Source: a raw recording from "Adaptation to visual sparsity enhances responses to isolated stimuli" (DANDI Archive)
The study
The authors image genetically targeted neurons of the motion-vision pathways in the optic lobe of living, head-fixed Drosophila while the fly views light and dark patterns. They ask how these neurons adapt to stimulus sparsity, that is, whether contrast changes are rare and isolated or dense.

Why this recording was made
It is one of many, covering several cell types and flies, and was not chosen for what it shows. Tm2 neurons (OFF-pathway medulla cells) express GCaMP6f (brighter = more calcium) in a female aged 2-7 days; listed genotype w_+;R28D05AD_UASGC6f;R82F12DBD_+. One optic-lobe plane. Top: fluorescence. Bottom: change from each pixel's median in this clip (grey none, white brighter, black dimmer). The clip is the first minute (0 to 59.69 s) of 15 min: 195 frames, each averaging 4 raw frames, about 0.31 s apart at the stated 13 frames/s (the file also carries a conflicting rate of 3). Stimuli, their times and the spatial scale are not recorded. Background was subtracted and the images smoothed; alignment jumps were undone in 31 raw frames. Remaining whole-image jumps are not neural activity; paired black and white edges may be tissue motion, faint stripes stray stimulus light, and speckle photon noise. The view may be rotated or mirrored.

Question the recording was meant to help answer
Does the calcium signal of Tm2 neurons change during visual stimulation, and does the response depend on how sparse the stimulus is?

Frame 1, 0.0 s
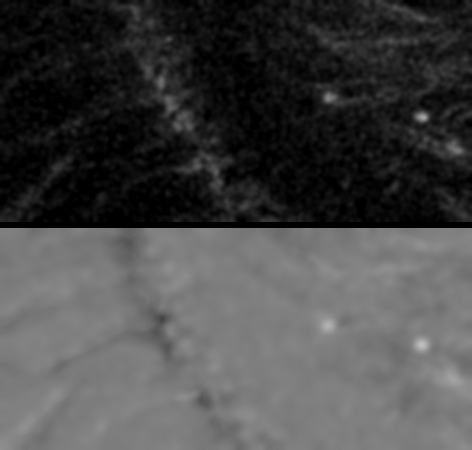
Tm2 neurons carry light decrements through the fly's OFF motion pathway. From other work, each columnar cell has its soma outside the medulla, collects input mainly from the lamina neuron L2 in the medulla, and sends an axon to the lobula, where it excites T5 dendrites with acetylcholine. Darkening depolarizes Tm2, calcium enters, and GCaMP6f brightens, although the indicator lags and smooths voltage. The experiment asks whether these responses rescale when contrast changes are rare rather than dense.

In this plane, Tm2 processes form a patchy oblique band, probably one layer of arbors or terminals from neighbouring columns, with thin neurites running toward it on one side. More fibres and a few bright puncta lie on the other side; the exact neuropil layer cannot be assigned from this view.

The cells show weak fluorescence overall, with no obvious band-wide calcium rise. Parts of the band and one neurite leading into it are below their one-minute median, while two isolated puncta are above theirs. The puncta could hold extra calcium, but the band is dark along one edge and lighter along the other, so the tissue may simply sit slightly differently from its usual position. One frame cannot separate these, and the stimulus state is unknown.

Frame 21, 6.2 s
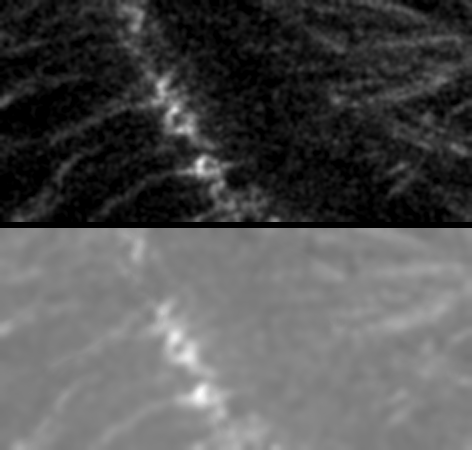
Calcium probably rises in several neighbouring Tm2 arbors from about 4 s, in two steps rather than one climb. Until about 3 s the band stays near its median. At 4.0-4.3 s the upper patch and part of the middle and lower clusters brighten; by 5.2 s the upper patch has faded and the lower cluster is strongest, together with the neurite joining it. The middle arbors then dim at 5.8 s and jump at 6.2 s, when the middle and lower clusters are brightest. Because medulla columns map visual space, this uneven timing would fit OFF input reaching columns at different moments, though no stimulus time is recorded here.

The gain has little matching dark edge, so sideways motion alone explains it poorly. However, the fibres on the far side gain about half their brightness between 4.9 and 6.2 s and sharpen with the arbors, so the tissue is also settling into a different depth. That shift probably explains a substantial part of the slow gain, but less of the quick dip and jump.

The two isolated puncta fade by about 2 s, before the band brightens. They do not share its time course, and either falling calcium or leaving the plane could explain their loss.

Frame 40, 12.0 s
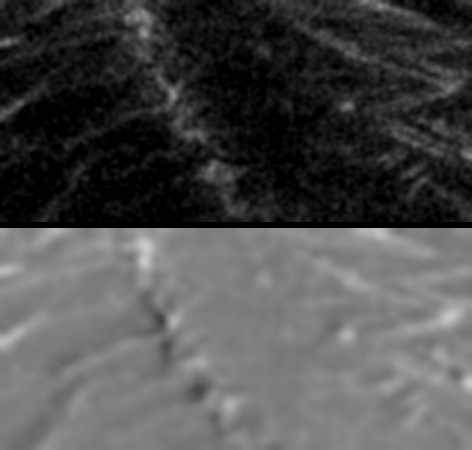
Tm2 calcium probably rises and falls in repeated pulses about 2 s apart, rather than holding a plateau. All parts of the band dim together at 7.7 s, by up to about a third, with the tissue in its usual place and the far fibres undimmed, so falling calcium is the likeliest cause. The band recovers to a peak near 8.6 s, dims sharply at 9.8 s, peaks again at 10.8 s and is faint by 12.0 s. GCaMP6f can follow this rhythm, since it normally clears within about a second. Other flies recorded over the same minute, one with Tm2 labelled and others with Tm1 or Mi1, pulse every 2.0 s through this period. A shared visual stimulus, such as a repeated flash, is therefore a probable cause, although its identity is unknown.

Movement is superimposed: the tissue shifts sideways at 8.0, 9.8-10.5 and 12.0 s, giving paired dark and light edges. Yet the arbors lie in nearly the same displaced position at 10.2 s and are much brighter than at 9.8 or 12.0 s, so position alone does not set their brightness. The upper patch brightens by 8.0 and 10.2 s, before the middle arbors peak, which could mean that those columns respond slightly earlier.

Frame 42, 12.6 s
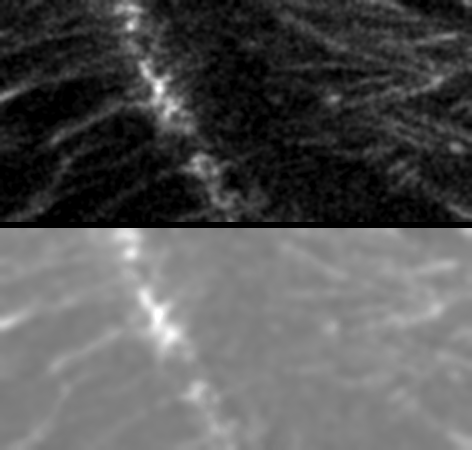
Tm2 arbors brighten again within about 0.6 s, probably the next calcium pulse, arriving about 2 s after the one at 10.8 s. At 12.3 s the middle and lower clusters gain half or more again over their 12.0 s signal while the tissue is still displaced to much the same place. By 12.6 s the middle cluster is strongest, well above its median with no matching dark edge. GCaMP6f can rise this fast, and the uneven gain along the band would fit stronger OFF input to some columns, though this cannot be checked without stimulus times.

Movement contributes to the second step: the band, the isolated punctum and the fibres return together by 12.6 s, and different fibres come into view on the far side, suggesting a change in depth as well. The neurite entering the middle cluster also brightens and sharpens, which either cause could produce.

So quick a recovery argues against adaptation or a lasting end to input at 12.0 s. That low point looks like the trough between two pulses, with displacement adding the dark edges.

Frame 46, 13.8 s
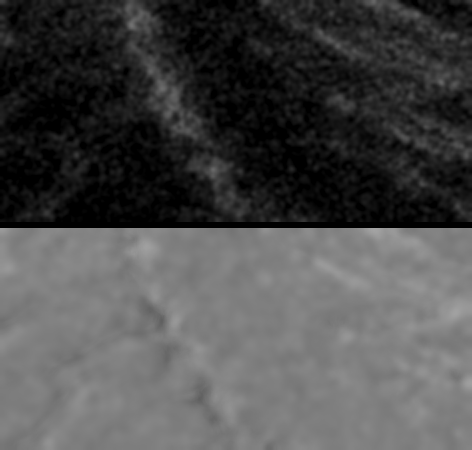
Tm2 calcium probably falls first, in some columns more than others, before tissue movement hides the signal. The middle cluster stays high through 12.9 s, then loses much of its gain by 13.2 s, while the upper patch is already weaker at 12.9 s and part of the lower cluster holds up. By 13.5 s the band and the fibres beyond it lie almost where they did at 12.6 s, and the neurite entering the middle cluster is still visible, yet that cluster is far dimmer. A fall over a few tenths of a second fits GCaMP6f decay as OFF input to those columns wanes, and supports a real calcium component in the 12.6 s brightening. The far fibres also dim somewhat, so a slight depth change may contribute.

The collapse at 13.8 s is different: arbors blur, incoming neurites nearly vanish, other fibres appear and the band gains paired dark and light edges. The tissue has left its usual plane, so this drop says little about Tm2 activity.

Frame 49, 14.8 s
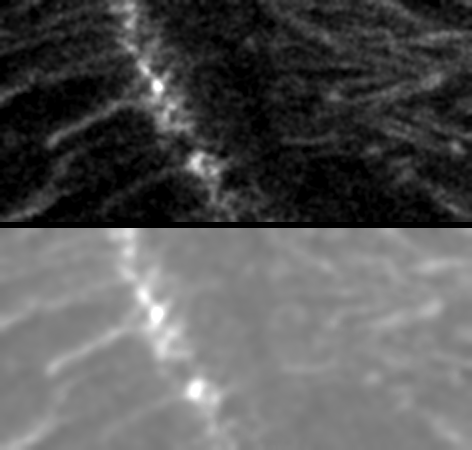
Tm2 calcium probably rises first in the upper columns and then, within about 0.6 s, in the middle and lower ones. The upper patch nearly doubles by 14.2 s while the middle and lower clusters stay dim, and it remains bright at 14.5 s, when the tissue has returned sideways even though its arbors and the fibres are blurred. That persistence favours a local calcium rise there, perhaps OFF input reaching those columns first.

By 14.8 s the middle and lower clusters brighten sharply. The arbors are crisp at both 14.2 and 14.8 s, so sharpness alone does not explain the gain. The band has moved, however, the neurite entering the middle cluster has appeared, and many fibres on both sides also rise above their median, so a change of plane probably enlarges the jump.

The peak comes about 2 s after the one at 12.6 s, continuing the earlier rhythm. Tm2, Tm1 and Mi1 neurons of other flies also peak at about 14.8-15.4 s in their first minute. A shared stimulus therefore probably contributes, although the same rhythm also appears in this fly's tissue movement.

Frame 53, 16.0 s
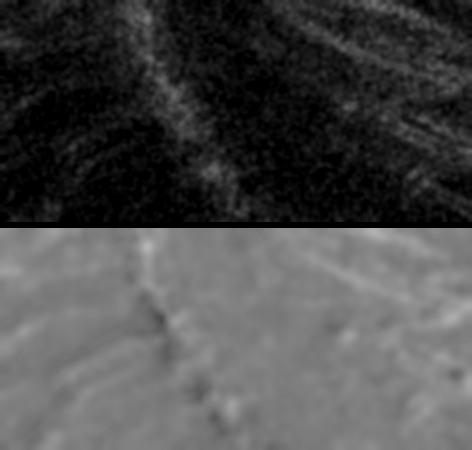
Tm2 calcium probably declines over about a second, with the upper columns returning to baseline before the middle and lower ones. From 14.8 to 15.7 s the arbors stay crisp and close to the same position, and the neurite entering the middle cluster remains visible, yet the gain shrinks step by step. The upper patch is near its median by 15.7 s, while one spot in the middle cluster and the lower cluster remain above theirs. This time course fits GCaMP6f decay as OFF input wanes, and the uneven fading fits columns with different input histories. It also strengthens the case for a calcium component in the 14.8 s jump. Fibres on both sides dim too, so calcium along the neurites or a slight depth change could contribute.

At 16.0 s the tissue moves again: the arbors blur and shift, different fibres appear and the band gains paired edges. That final drop is therefore not evidence that Tm2 cells were inhibited.

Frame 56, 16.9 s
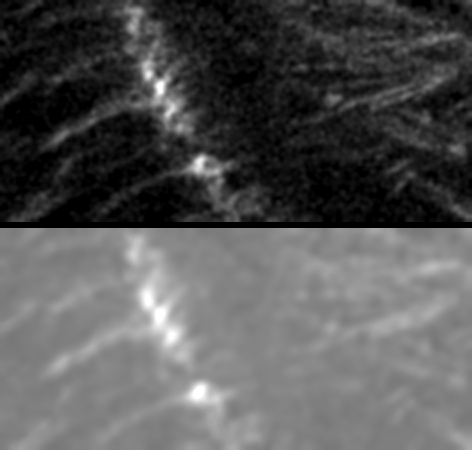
Tm2 calcium probably rises again, first in the upper columns, then in the lower and middle ones, as the tissue swings back into place. The upper patch brightens at 16.3 s while the band keeps nearly its 16.0 s position, with dark edges still beside the middle and lower clusters, so sideways motion explains this step poorly. Some fibres on both sides brighten too, so a depth change may contribute. At 16.6 s the lower cluster rises, while the middle one stays near its median.

By 16.9 s three or so middle arbors and the lower ring gain strongly, but two incoming neurites sharpen and different far fibres appear, so focus adds to this jump. Yet at 15.7 s the arbors were also crisp and much weaker, which favours added calcium.

The band has now pulsed seven times since about 4 s, on average every 2.1 s, and the upper columns led by about 0.3-0.6 s in most of the later pulses. Tm2, Tm1 and Mi1 neurons of other flies also pulse seven times between about 4 and 18 s. In the other Tm2 fly the tissue hardly moves with the pulses, so movement is not needed to produce them. The pulses here are therefore probably visual, with a matching tissue movement on top that distorts their size and perhaps their order.

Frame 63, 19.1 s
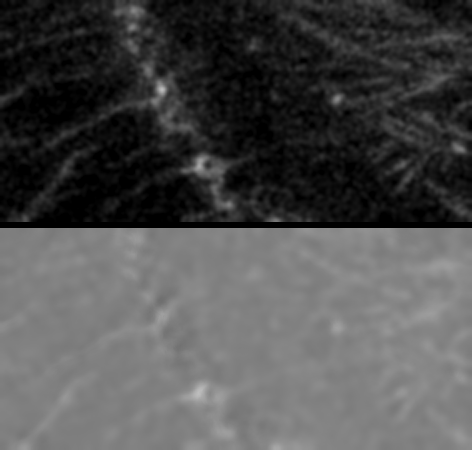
Tm2 calcium probably falls back toward baseline within about a second, with most of the loss in the first 0.6 s, as expected for GCaMP6f decay once OFF input wanes. The arbors stay close to the same place and mostly resolved, yet gain drops along the whole band at 17.2 s and again at 17.5 s. This supports a calcium component in the 16.9 s peak. No new pulse follows by 19.1 s, although about 2.1 s has passed, and the tissue also stays still. The rhythmic drive has therefore probably stopped; the pulses of the other flies also end at about 17-18 s.

The columns do not fade together. Lower arbors of the middle cluster lose most of their gain by 17.2 s, the upper patch is near its median by 17.8 s, and one middle spot and the lower ring keep a small excess through 18.8 s. By 19.1 s only the lower ring stands out clearly.

The neurite entering the middle cluster dims, then partly recovers at 17.8 and 18.8 s without a matching band-wide rise, so small depth shifts probably continue. The faint dark patches beside the middle arbors lie next to light edges, so they are not evidence of inhibition below baseline.

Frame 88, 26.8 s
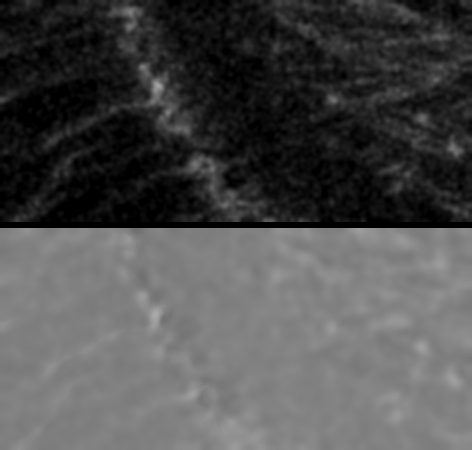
Tm2 calcium stays near baseline for several seconds, with only modest, uneven fluctuations along the band and no return of the 2 s pulses. The spot at the middle neurite's junction rises slowly to about a fifth above its 20.3 s level at 24.0-24.3 s, with the arbors just below it. An upper spot gains at 25.5-26.2 s as the middle one weakens. The lower ring changes little until about 24 s, so the columns do not clearly take turns.

Through 24.3 s the arbors stay resolved and nearly in place, so sideways movement alone explains these gains poorly. Yet they are small, and slow depth drift or spontaneous calcium could produce them. The other Tm2 fly is almost flat from about 19 to 25 s, which suggests a blank or unchanging screen and makes locally timed OFF input a weak explanation here.

At 25.5 s dark edges flank the band, so displacement may add to the upper gain. By 26.8 s the arbors blur, the lower ring and the middle spot have lost a quarter or more of their signal, and other far puncta appear; a changed plane probably explains much of that loss, though calcium may also have fallen.

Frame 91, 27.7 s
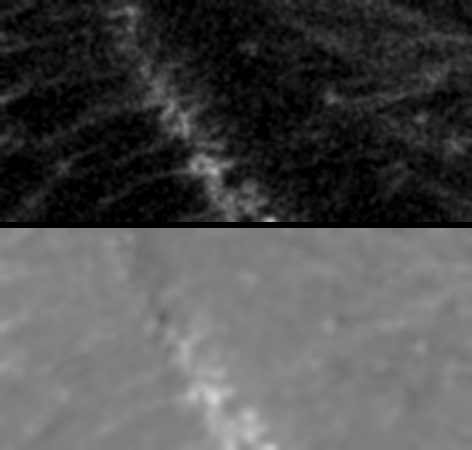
Tm2 calcium probably rises in the lower columns at the end of this interval, while the upper columns show no matching gain. The lower ring stays close to its median through 27.4 s, then by 27.7 s it and the arbors beyond it gain strongly, with little dark edge beside them. The ring moves little over this interval. At 26.8 s the neurite entering it was also visible, yet the ring was much dimmer, so a return of that neurite to the plane does not fully explain the rise. A jump within about 0.3 s fits GCaMP6f responding to OFF input confined to some columns.

Movement still contributes. The middle arbors differ in shape from frame to frame, and their brightest spot at 26.8 s gives way to a dark edge by 27.7 s, when many far fibres have also faded. The loss there therefore probably reflects displacement at least as much as falling calcium, and is not evidence of inhibition.

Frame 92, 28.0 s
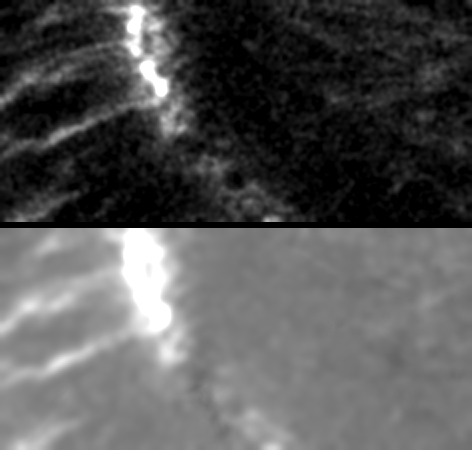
Tm2 cells in the upper columns probably undergo a strong, shared calcium rise, the clearest candidate for a visual response so far. Within 0.3 s, a continuous row of arbors from the upper patch to the top of the middle cluster becomes about five times brighter, far above any frame described earlier, and some arbors reach the top of the display range. The neurites leading toward them brighten about threefold, as expected if depolarization opens calcium channels along much of each cell.

The gain has almost no matching dark edge and the band stays nearly in place, so sideways motion explains little. Depth does change, however: the far fibres have lost about a third of their brightness since 27.1 s, and the neurites and rings become crisper, so bringing brighter parts of the cells into the plane may add to the rise. A Tm2 fly and a Tm1 fly recorded over the same minute show a similarly strong rise within about a second of this one, starting at the same end of the band as displayed. That coincidence favours a shared stimulus over chance movement.

The lower ring loses most of its 27.7 s gain. Calcium decay or refocusing could explain that. Local darkening confined to part of visual space would fit this uneven response, but the stimulus is not recorded.

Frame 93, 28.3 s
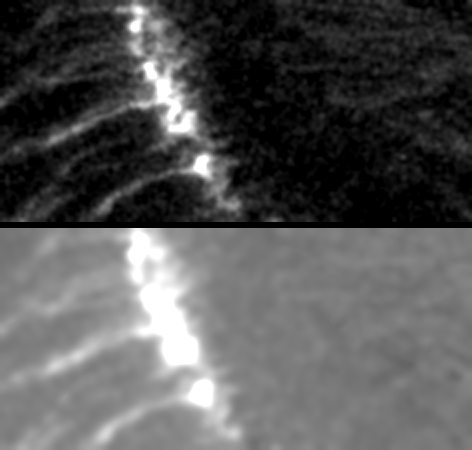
Strong Tm2 calcium now involves successive columns down the band, so the 28.0 s rise looks like the start of a spreading response rather than one confined to the upper columns. The arbors just below the junction with the middle neurite were faint at 28.0 s and are now very bright around a dark core, in almost the same place and beside a neurite that barely changes. Calcium explains that step better than displacement. Meanwhile the upper arbors keep their positions but lose part of their gain, as GCaMP6f would if their OFF input were already waning. A dark edge crossing neighbouring points of the visual field could produce this order.

Farther down, the lower cluster triples its signal. Its brightest arbor sits where the lower ring was at 27.7 s and is fed by the same incoming neurite, so this is probably the same column joining the response. The neurite and the ring's outline had blurred at 28.0 s, so their return to focus probably adds to the gain and part of the rise may have been missed then.

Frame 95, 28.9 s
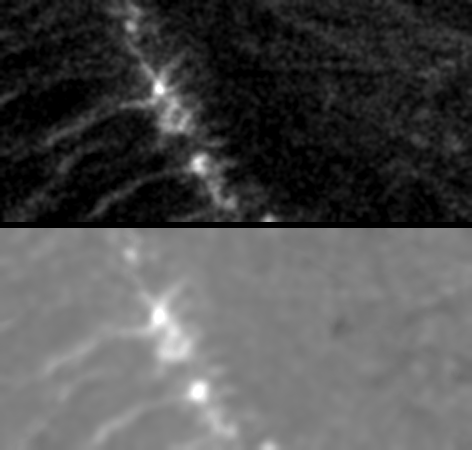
Tm2 calcium now falls in the upper and middle columns while it is still rising lower down, which supports a response travelling along the band. By 28.6 s the upper and middle arbors lose much of their gain. Over the same step, the arbors just beyond the lower neurite's bright arbor strengthen by about half, with that arbor and its neurite nearly in place. Those arbors then dim by 28.9 s. The response therefore runs from the upper to the lowest visible columns in about 0.6 s. A dark edge moving across the visual field could produce this order, and the same direction along the band is seen at about this time in another Tm2 fly and a Tm1 fly. A spot at the border of the view reappears at 28.9 s, but it was also present before the response, so it is not evidence of a next column.

The fast fall, with the junction's excess signal halving in about half a second, fits GCaMP6f clearance after brief OFF input better than sustained drive. The arbor at the middle neurite's junction and the lower bright arbor keep the most calcium signal.

At 28.9 s thin processes emerge among the upper arbors and far puncta appear, so a depth change probably exaggerates the final loss. Nothing here distinguishes ended input from adaptation.

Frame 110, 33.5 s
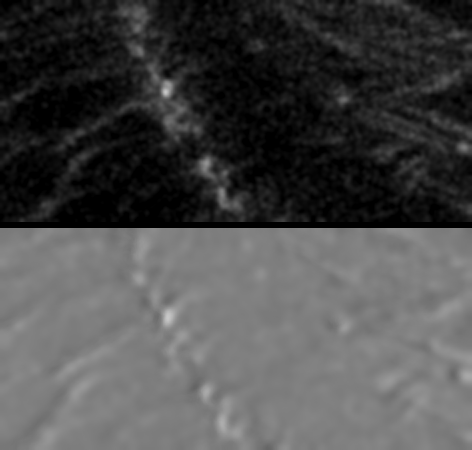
Tm2 calcium finishes clearing from most of the band within about 0.6 s, and the strong response does not recur in the frames that follow. By 29.5 s the middle arbors and the lower bright arbor have lost most of their gain while staying nearly in place, so the fall fits GCaMP6f decay after brief OFF input. A spot at the lower edge of the view is still bright at 29.5 s and fades by 30.5 s. It was already present before the response and it brightens and dims as the tissue shifts across that border, so it probably reflects position rather than calcium travelling farther.

At 30.5 s the arbors blur, so focus probably contributes to the low signal there. The arbor at the middle neurite's junction then regains modest signal by 31.4 s, with little displacement, perhaps from weak local input or refocusing. From 32.0 s the band shifts sideways, gains paired edges and far fibres emerge, so the small gains through 33.5 s mostly reflect tissue position. They reveal neither a new visual response nor adaptation.

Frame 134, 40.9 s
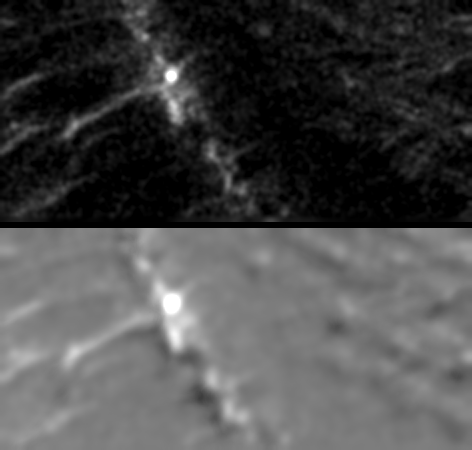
A second Tm2 calcium response probably travels along the band, this time from the lowest columns upward, before one middle process brightens strongly. The whole band dims by about a fifth at 34.2 s and more by 37.5 s, with blur, which a change of depth explains better than inhibition. At 38.2 s the lowest arbors triple and the lower ring doubles while the middle arbors stay dark. By 38.5 s the middle arbors and the junction nearly double as the lowest ones fade, and by 38.8 s the junction is brightest. The band moves little over these steps, so displacement explains the order poorly. It reverses the 28 s sequence, as an edge crossing the visual field the other way could do. Another Tm2 fly and a Tm1 fly also show a reversed wave, at about 38.5-40 s. The upper columns gain little here.

The junction arbor and its neurite then stay raised through 40.3 s, and by 40.9 s that arbor is intensely bright, with the one just below it also elevated. Calcium entering along a depolarized cell would fit this. However, the whole image has jumped at 40.6 s, the lower cluster has paired edges and several other neurites sharpen. A brighter part of the junction process may therefore have entered the plane, exaggerating this last rise.

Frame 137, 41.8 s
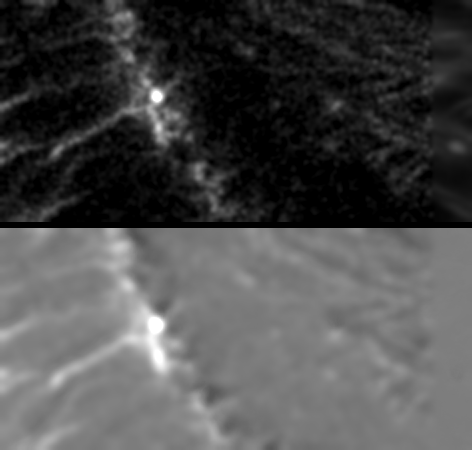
One Tm2 process in the middle columns probably keeps its high calcium for nearly a second, rather than a new cell joining it. The junction arbor stays intensely bright at 41.2 s, and although two spots appear at 41.5 s, its neurite and the arbor below are doubled along with it. That fits the same process averaged at two positions during a jump, because by 41.8 s a single, equally compact spot remains, displaced with its neurite and the rest of the band.

The brightness therefore travels with the process, so stray light or sideways motion cannot account for it. Holding this long, GCaMP6f would need continued or repeated depolarization, perhaps from lasting OFF input to that column. Yet with little visible decay, a constitutively bright process held in the plane fits just as well, which weakens my earlier preference for a visual response.

The upper gain at 41.8 s has dark edges alongside, so it mostly reflects displacement, with no sign of spread as at 28 s.

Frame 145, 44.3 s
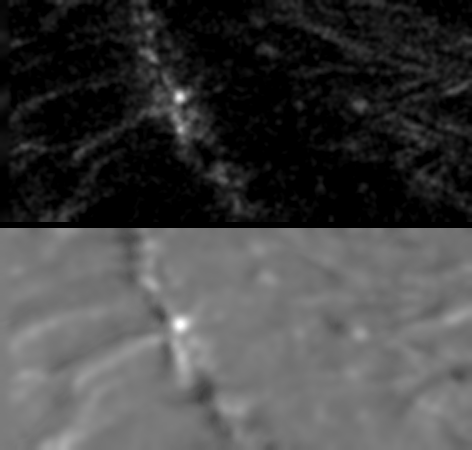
Calcium in the middle-column Tm2 process probably declines slowly, but its signal persists far longer than GCaMP6f would need to clear after one brief OFF input. From 41.8 to 43.1 s the junction arbor stays in place and loses only part of its brightness, although its core is too bright for the display to show a small decay. The arbor below and the neurite also weaken modestly and remain sharp. Waning sustained input, adaptation or a slow depth drift would each fit this shared decline.

The sudden loss at 43.4 s is partly different: arbors and neurites blur together and the single spot becomes two fainter ones, so the process was probably averaged at two positions as the tissue jumped. By 44.3 s a compact junction spot returns with its neurite, displaced along with the whole band. The sharp spot does not mean calcium rose again, because the signal summed over the junction and the arbor below is about 30% lower than at 43.1 s. The loss therefore continued beneath the movement, through falling calcium, a changing plane or both. The dark edge along the band reflects displacement, not inhibition.

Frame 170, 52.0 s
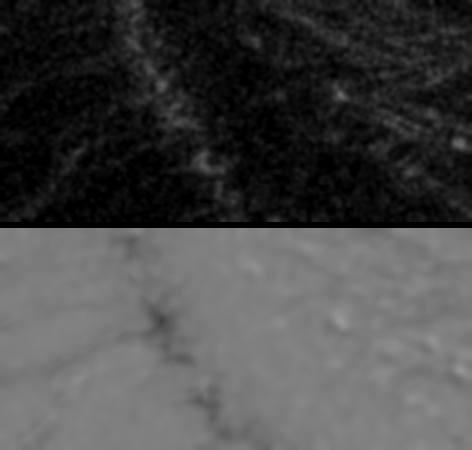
Tm2 calcium probably settles to a low level across the band, and no strong transient like that at 28 s appears. Only the lowest arbors gain, weakly and briefly, at 48.3 s. The junction arbor has lost most of its signal by 45.5 s as the arbors blur, partly recovers at 46.8 s as a compact spot beside its sharpened neurite, then remains faint from 48.0 s. That brief return again shows that depth affects its brightness. Yet the spot stays dim while nearby arbors remain partly resolved, so calcium may also have cleared after 44.3 s.

The silence is notable, because other flies recorded over the same minute, with Tm2, Tm1 or Mi1 labelled, respond strongly at about 45.5-48 s. Here the tissue is displaced sideways for most of 44-50 s, and the band is far dimmer than before the movement, so the plane may have left the responsive arbors. A true failure to respond cannot be excluded.

By 52.0 s the band and the middle neurite's usual path lie below their medians with little matching gain, while some far fibres stay visible. A changed plane probably contributes. Because the median includes active periods, resting calcium could also look dark, so this is not evidence of inhibition or adaptation.

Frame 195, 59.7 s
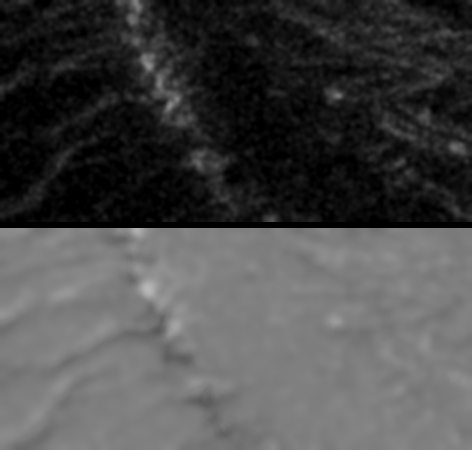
Tm2 calcium probably rises in brief, modest transients that involve different columns each time. From a quiet band, the arbors just below the middle junction gain about 80% at 54.8 s, hold through 55.1 s and are nearly back by 55.4 s; the lower ring gains less and the junction itself hardly changes. At 58.8 s arbors along most of the band brighten together for about 0.3 s, most clearly in the lower middle arbors and the lower ring. By 59.7 s a row of upper and middle arbors brightens again, while the lower ring barely changes.

The band keeps almost the same position across each step and the far fibres change little, so sideways displacement explains these gains poorly. Their selectivity favours calcium, perhaps from OFF input to those columns, although arbors and neurites also sharpen late, so refocusing probably adds to the last rise. All are far weaker than at 28 s, and the decay of the last is not seen. Incoming neurites emerge gradually from about 54.5 s, as expected if the tissue drifts slowly in depth.

The middle neurite now runs beside a dark trace along its usual path, so a lasting shift explains part of the loss seen at 52.0 s. Weak responses here cannot be read as adaptation to sparsity, because stimulus times are missing and the plane has changed.

